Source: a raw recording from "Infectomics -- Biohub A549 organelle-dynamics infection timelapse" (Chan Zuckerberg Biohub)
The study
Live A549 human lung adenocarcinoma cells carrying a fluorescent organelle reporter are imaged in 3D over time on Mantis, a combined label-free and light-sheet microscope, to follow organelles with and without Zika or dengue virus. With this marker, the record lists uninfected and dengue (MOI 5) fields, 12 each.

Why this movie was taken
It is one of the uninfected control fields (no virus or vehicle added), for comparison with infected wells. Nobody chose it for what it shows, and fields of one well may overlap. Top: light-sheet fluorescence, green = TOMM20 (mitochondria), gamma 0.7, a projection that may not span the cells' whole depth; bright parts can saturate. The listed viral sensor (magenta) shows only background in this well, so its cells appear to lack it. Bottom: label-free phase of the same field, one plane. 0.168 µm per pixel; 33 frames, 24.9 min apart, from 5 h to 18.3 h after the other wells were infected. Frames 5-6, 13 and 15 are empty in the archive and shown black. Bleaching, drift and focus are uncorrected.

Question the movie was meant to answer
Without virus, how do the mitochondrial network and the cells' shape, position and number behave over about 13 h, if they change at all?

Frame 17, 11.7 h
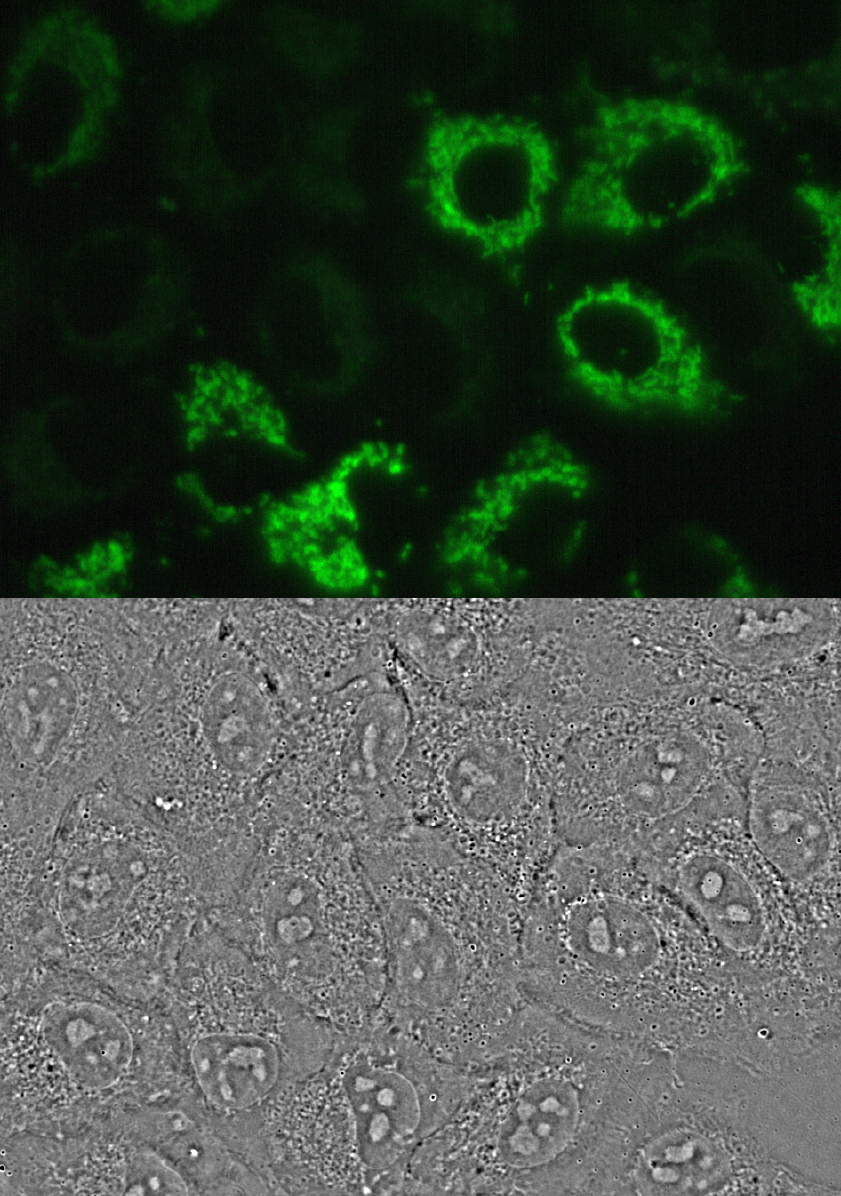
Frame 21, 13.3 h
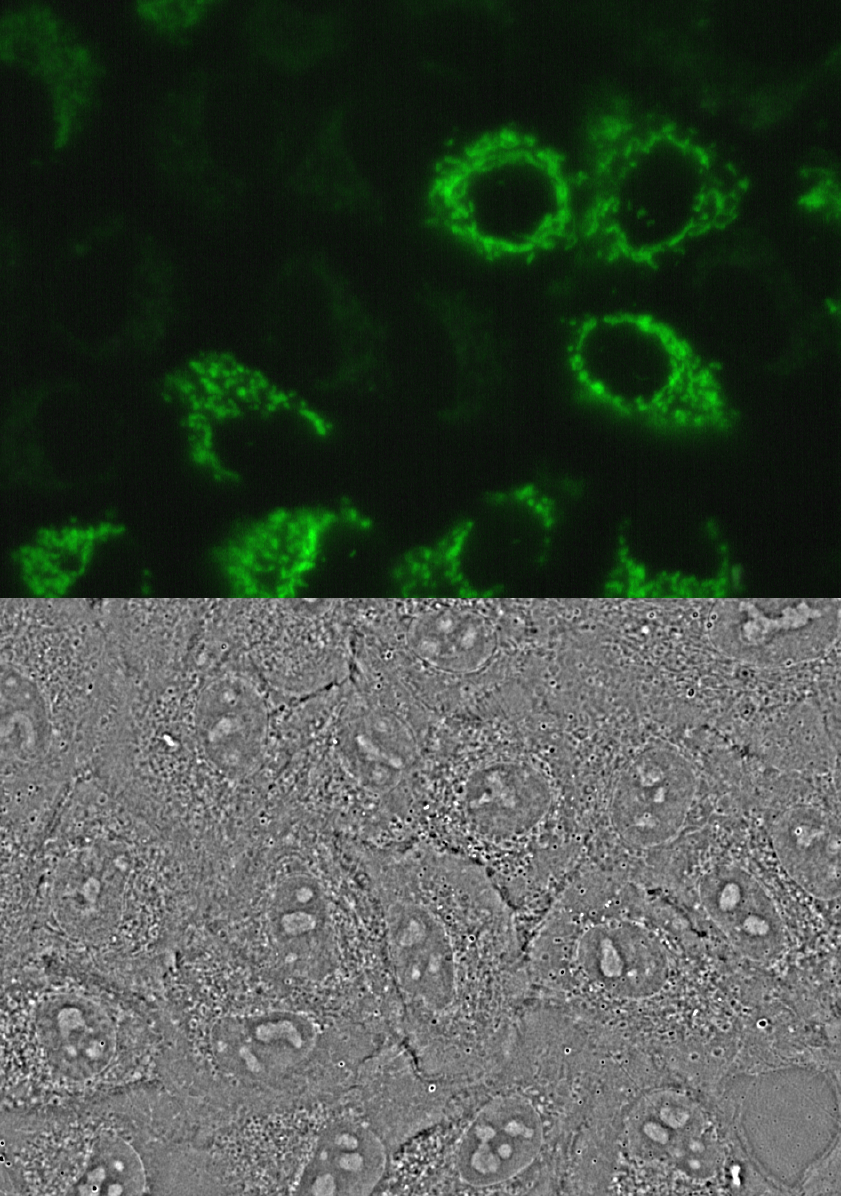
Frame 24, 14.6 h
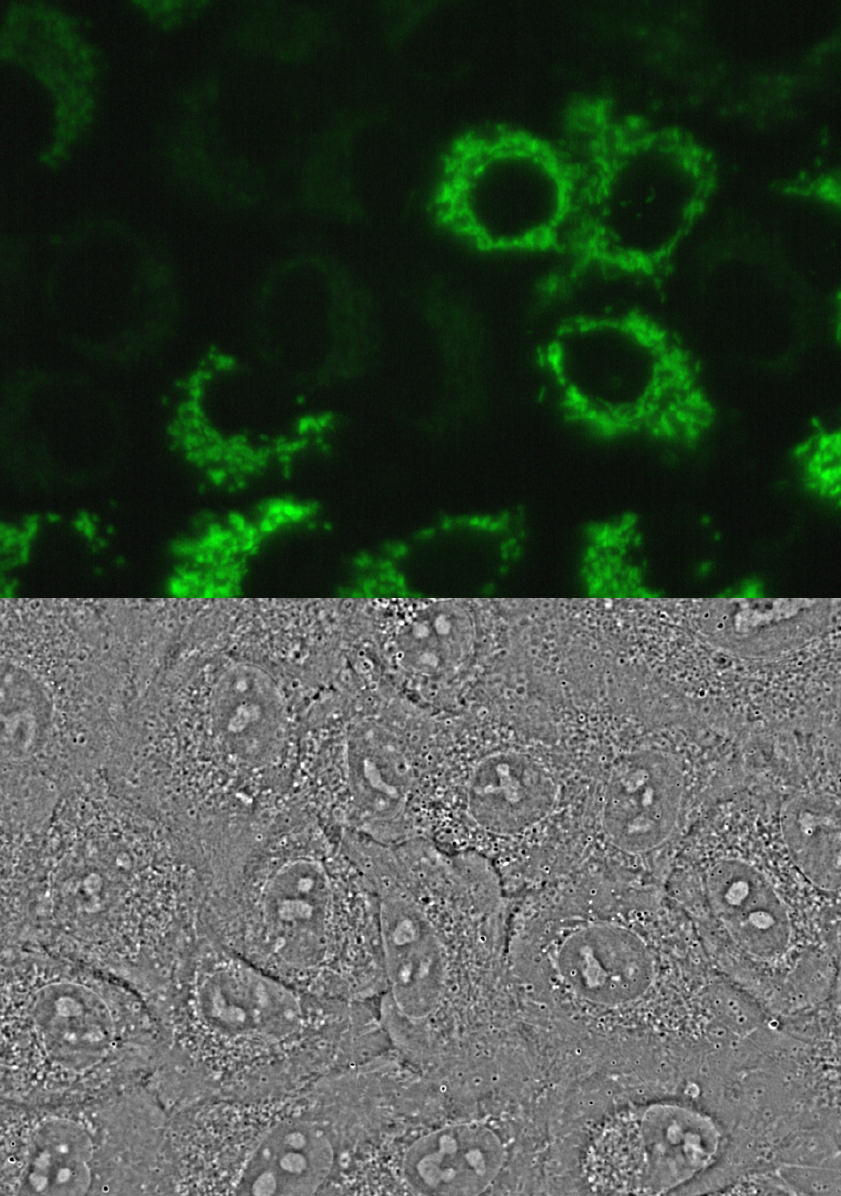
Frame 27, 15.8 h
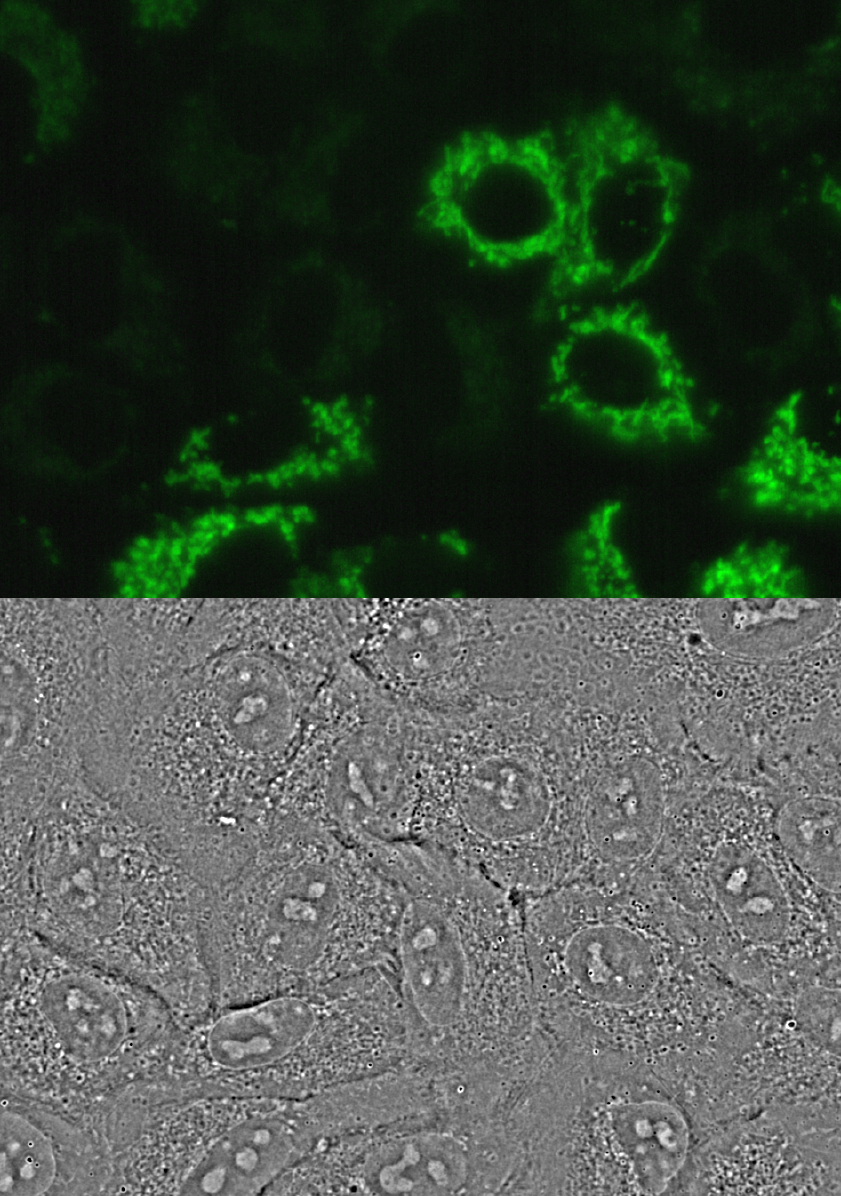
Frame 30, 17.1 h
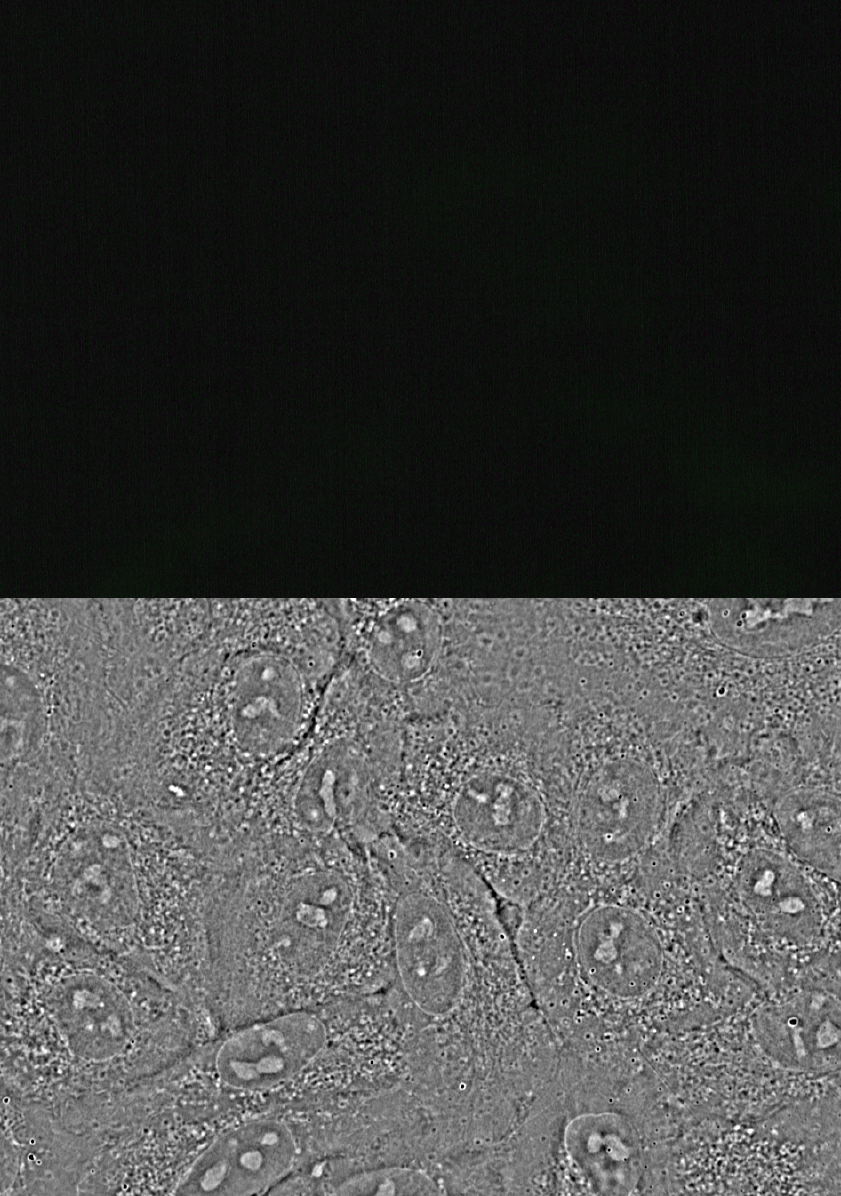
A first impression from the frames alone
The nucleus rotates about half a turn, opposite to the sense expected from neighbour shear. Seen: between 13.3 and 15.0 h the large nucleolus passes from the top of the nucleus to its left side and then to the bottom (counterclockwise), and the smaller nucleolus swings opposite it. The nuclei below move left while the cells above stay put or move slightly right. Established: nuclei can rotate in cultured cells through microtubule motors and actomyosin. Inference: with the lower neighbours moving left and the upper ones static or moving right, passive rolling should be clockwise. The observed sense is the reverse, so an internal torque or contact with a side neighbour is more likely than simple shear. My earlier suggestion that passing neighbours roll the nucleus is therefore weakened for the upper and lower neighbours.

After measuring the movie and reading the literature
A nucleus turns half round as mitochondria relocate
In one uninfected lung cancer cell, about four hours after it was born by division, the nucleus turned a little over half a turn in about 1.7 hours while its cap of mitochondria shifted to the other side in the same direction, and one other nucleus in the same field turned about a quarter turn the opposite way at about the same time.

What was not tested comes first. Cause was not tested: no cytoskeletal label, perturbation or minute-scale 3D data, and no count of cells that repolarise without turning. The survey of other movies failed its positive control, so neither rarity nor absence elsewhere is claimed. Rigid co-rotation of mitochondria was tested and not supported.

What is seen is a real half turn in one nucleus. Its cell came from a division: mottled nucleus at 8.7 h, rounded at 9.2 h, divided by 9.6 h. From 10.4 to 13.3 h the nucleus kept its orientation within 14 degrees, then turned about 198 degrees counterclockwise by 15.0 h and stayed near that angle. Three nucleoli kept the same handedness in 19 of 19 frames; a rigid fit leaves 1-5 px of error against 14-22 px mirrored. Image correlation agrees. The 103-degree step is undersampled; its sign rests on its neighbours.

The first reader missed that the TOMM20 cap moved round the nucleus in the same sense and frames, from above, past the left, to below and right. Its shape changed, and step-by-step profile shifts were near zero at the fastest turn, so this is relocation in the same sense, not proven joint rotation.

A second nucleus turned about 102 degrees clockwise in frames 20-24, with phase granules moving right to below to left. So 2 of 2 turning nuclei show organelles changing sides in the same sense, and the two senses differ. The division history of the second cell was not traced, and its mirror test was not run.

Far-field neighbour motion would favour clockwise rolling of the first nucleus, supporting the reader's direction argument. It is thin: 2-4 blocks below, upper cells static, and shear almost gone when rotation peaked. Passive rolling is unlikely, not excluded.

Could the data format have made this? The phase is one plane, so tilt or focus may distort distances, but cannot produce a same-handed turn through 198 degrees; drift cannot rotate. The fluorescence is a projection that may miss depth, and masks were needed against a bright neighbour, so mitochondrial angles are softer.

Nuclear rotation with cytoplasmic circulation is known: PMC12387757 shows it in isolated Caco-2 cells, always clockwise and attributed to dorsal actomyosin. What remains new is the instance: single, stopping episodes of both senses in crowded A549 cells. That polarity change drives them is an inference from two cells. The record reports no results.

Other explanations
1. Spontaneous intracellular rotation, actomyosin-driven, with no link to polarity: allows either sense; the mitochondria would simply be carried or rearranged. Against, a single episode that stops; this does not exclude it. About 0.27.
2. Passive rolling or local contact with neighbours: far-field motion below, above and right gives the wrong sense, but only 2-4 blocks below, single-plane contacts, and shear near zero at the fastest turn. Not excluded. About 0.15.
3. A fixed intrinsic chirality: 2 nuclei turned in opposite senses in overlapping frames, which speaks against one fixed sense, but two cells cannot exclude a population bias. About 0.05.
4. Mismatch, flip, drift or focus artefact: rejected for the target by handedness and fit error. Under 0.03. The mirror test was not run for the second nucleus, which lies near the frame edge.

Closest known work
Nearest, opened in passages: PMC12387757. Singly isolated Caco-2 cells; the nucleus rotates together with circulating cytoplasm, measured by the line joining two nucleoli; dorsal actomyosin is the proposed driver; always clockwise. Same: nuclear rotation with cytoplasm moving in the same sense, same readout. Left as new: only the instance, namely A549 cells in a crowded field, a single episode that stops, one turn in each sense, with mitochondria labelled in one.
Kumar et al. 2014, Scientific Reports, 'Actomyosin contractility rotates the cell nucleus': NOT opened, known only as described in PMC12387757; an achiral model allowing either sense.
PMC6237597 (opened in passages): nuclear rotation mentioned in Caco-2 during formation of a confluent epithelium.
PMC8963884 (opened in passages): RPE1 nucleus-Golgi axis reorients toward induced protrusion in 1-3 h; similar time scale, but the axis and not the nucleus itself.
PMC6373915 (opened in passages): nuclear long axis and Golgi orientation in fibroblasts; no nucleolar tracking in the passages read.

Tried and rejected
Automated rotation survey: failed its positive control, so no rate or absence is claimed; several hits unviewed or unresolved. The +138 hit in the main movie was a mitotic area and the field_A_1_000001 hit lay at a cell edge. Rigid co-rotation of the mitochondrial cap: not supported. First mitochondrial angles were contaminated by the lower neighbour in frames 14-19 and replaced by a check. A check failed on a print error and was redone as a check. Whether mitochondria lead the nucleus (cap +20 and nucleus +1 degree from frame 20 to 21) is not claimed: one frame, one cell.

